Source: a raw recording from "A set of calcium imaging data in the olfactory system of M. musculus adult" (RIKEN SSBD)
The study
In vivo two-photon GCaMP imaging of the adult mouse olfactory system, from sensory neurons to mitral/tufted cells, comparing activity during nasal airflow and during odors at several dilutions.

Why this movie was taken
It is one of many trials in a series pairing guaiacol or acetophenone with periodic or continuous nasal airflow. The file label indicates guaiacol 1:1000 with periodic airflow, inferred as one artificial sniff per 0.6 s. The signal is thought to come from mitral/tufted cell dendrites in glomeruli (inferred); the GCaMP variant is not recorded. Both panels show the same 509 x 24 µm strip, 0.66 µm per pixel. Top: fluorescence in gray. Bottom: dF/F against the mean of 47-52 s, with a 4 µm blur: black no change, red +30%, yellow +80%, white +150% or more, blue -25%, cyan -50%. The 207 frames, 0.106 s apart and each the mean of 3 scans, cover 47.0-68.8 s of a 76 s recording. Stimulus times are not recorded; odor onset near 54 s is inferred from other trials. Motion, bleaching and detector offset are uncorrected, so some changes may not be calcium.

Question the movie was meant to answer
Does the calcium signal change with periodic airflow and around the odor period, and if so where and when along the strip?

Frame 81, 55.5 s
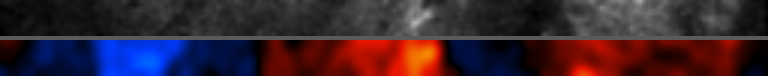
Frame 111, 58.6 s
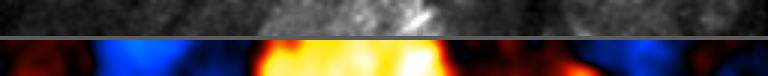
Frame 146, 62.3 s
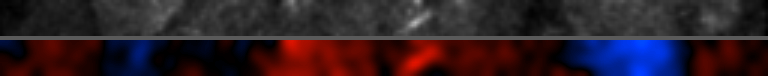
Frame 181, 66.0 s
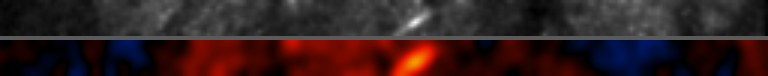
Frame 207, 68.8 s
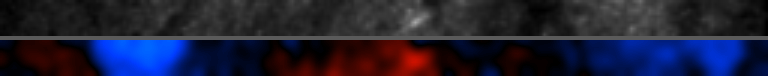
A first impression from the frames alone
Airflow-paced pulses collapse after odor, then grow again over several sniffs. Seen: the middle group's pulses shrink from about 75% to 10-15% above its mean between 60.5 and 62.3 s. Over the next sniffs they grow again, to about 20-25% across the group and nearly 80% at the process core by 66.0 s, against 5-7% before odor. The kymograph at the inner border shows the same order: a minimum near 62 s, then a train of stronger pulses until the end. Inference: guaiacol simply washing out should leave a monotonic decline, so a dip followed by growth suggests two processes. Quick odor loss or brief inhibition could be followed by slow sensitization of the sensory input or of the mitral/tufted dendrites, such as facilitated release, fading GABA-B inhibition or a raised burst tendency. Odor desorbing late from the mucosa or tubing is the main alternative.

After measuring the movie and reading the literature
Airflow-paced activity dips, then regrows, after odor
In one recording, glomeruli excited by a smell kept pulsing with each puff of air after the smell ended, first weakly and then more strongly over about seven sniffs, possibly because leftover odor was still reaching the nose while a slow suppression wore off, though the cause was not tested.

Limits first. The regrowth was seen in one guaiacol trial, the only one of its kind available; the same glomerular group showed no such regrowth in two acetophenone periodic or two continuous trials. No odor sensor, blank-air trial, pressure trace or sensory-axon recording exists, so cause is untested.

What is seen: the middle group barely responds to plain airflow and strongly to guaiacol. After odor its airflow-paced pulses fall to 2-3 times their pre-odor size near 62.5 s, then grow until about 66.6 s (0.63 to 0.94, z 6.4; process 0.68 to 1.12, z 3.9), easing to 0.79 in the group by 68.2 s. None of the six other regions grew significantly. My first trend test (rho 0.93 and 0.98) used a selected window; run to the end of the movie it is 0.81 and 0.87, and it vanishes if the collapse itself is included. One pooled pre-odor fluctuation (0.36) exceeded the group's growth, though the group itself varied only from 0.21 to 0.28. In-plane motion is excluded, depth motion is not testable. Averaging three scans per frame could not produce growth in one region only.

The other movies suggest two parts. Under continuous airflow the same group sinks below baseline after odor and recovers over about five seconds (2 of 2), and the troughs in the main movie follow a similar course. A slow suppression is shown; whether adaptation, afterhyperpolarization or inhibition is not.

The second part needs pulsed air: enlarged post-odor pulses occur in 3 of 3 periodic and 0 of 2 continuous trials. After acetophenone they are near odor-period size and decline slowly, against the regrowth pattern, while the right glomerulus falls silent and re-emerges with growing pulses at 66-68 s (2 of 2).

In both acetophenone trials the middle group's phase jumps at odor end from about 0.8 to 0.4, settling near 0.47; the right glomerulus, about 0.13 before, returns near 0.5. A shared new phase suggests a common odor-borne drive, such as odor left in nose or tubing. This is inference. In guaiacol the phase moves by only about 0.05, so an enhanced airflow response remains possible there, and the maps cannot decide.

I conclude that a lingering drive, more likely residual odor than sensitization, is unmasked as suppression fades. The first reader's observation stands; its two-process inference is partly supported, and sensitization is not shown.

Nearest print: post-odor suppression and persistent OFF activity in mouse glomeruli (PMC13066794). The airflow-paced pulses after odor, their regrowth and the phase jump were not found, but the probable source paper could not be read.

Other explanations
1) Sensitized airflow response. For: guaiacol pulses stay near the pre-odor phase; within the group the late map resembles the pre-odor map (r=0.85) more than the odor map (0.68); needs pulsed air. Against: the late map correlates equally with resting brightness (0.86), and near-saturated odor responses may flatten the odor map; the acetophenone phase jump (2 of 2 trials) does not fit simple amplification. About 25%.
2) A late second wave of odor in tubing or valve. For: untested, no sensor; a single trial could contain one. Against: acetophenone pulses in the group are already full-sized by about 61.4 s and then decline (2 of 2). About 12%.
3) Depth motion. Untestable in one plane. Against: 0 of 6 other regions grew significantly. About 3%.
4) Beat between the 0.106 s sampling and the 0.6 s sniff. Against: two-cycle harmonic fits show the same growth. Below 2%.
5) Spontaneous drift of sniff amplitude. For: one of the pooled pre-odor changes (maximum 0.36) exceeded the group's +0.31. Against: the group itself varied only 0.21-0.28 before odor. About 5%.
6) Network rebound after inhibition: not separable from 1; the group was excited by odor and does not overshoot in continuous trials by 68 s (2 of 2).

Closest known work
Nearest: PMC13066794 (opened): mouse glomeruli and locust neurons have OFF responses lasting seconds after odor, anticorrelated with ON responses, with suppression of odor-excited glomeruli after offset and rebound of suppressed ones; acetophenone is among the odors. Same: post-odor suppression of excited glomeruli. Left as new: the airflow-paced pulses after odor, their regrowth (1 trial) and the phase jump (2 trials); not seen in the passages read.
PMC13116878 (opened): airflow-dependent basal glomerular activity; says patterned or unpatterned airflow evokes responses in about half of glomeruli. Differs: no post-odor change in the passages read.
PMC4585128 (opened): glomerular habituation after 30 s odor, recovering by 6 min, attributed to the periphery. Differs: minutes, tested with odor, no overshoot.
PMC3578271 (opened): transient OFF responses in juxtaglomerular cells; not airflow-paced trains.
PMC6397952 (opened): mitral/tufted cells encode concentration steps between sniffs; no regrowth in the passages read.
PMC4208450 (opened): artificial sniffing and retronasal input in rats; nothing on residual odor in the passages found.
PMC5719977 (abstract only): mitral cells adapt to continuous odor backgrounds.

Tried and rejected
Sampling beat: rejected by two-cycle fits. In-plane motion: rejected. Common gain or focus change: the other 6 regions show no significant growth. Selected trend window: my first p values were too strong; with unselected ends the trend holds from 61.9 s on but not from 61.3 s. Pre-odor null: one pooled change exceeded the group's growth. Spatial maps did not decide between sensitization and residual odor. Build-up between trials: acetophenone trials 51 and 52 have similar pre-odor pulses (trial order assumed).
Processing of the data: frames are means of 3 scans, the gray panel is smoothed, and excerpted at 68.8 of 76 s. Averaging is the same in every frame and blurs pulses equally, so it could not create a local, one-region growth; sampling beat was tested. The excerpt hides whether the pulses return to pre-odor size. Ten literature searches found no report of regrowing airflow-paced pulses after odor.

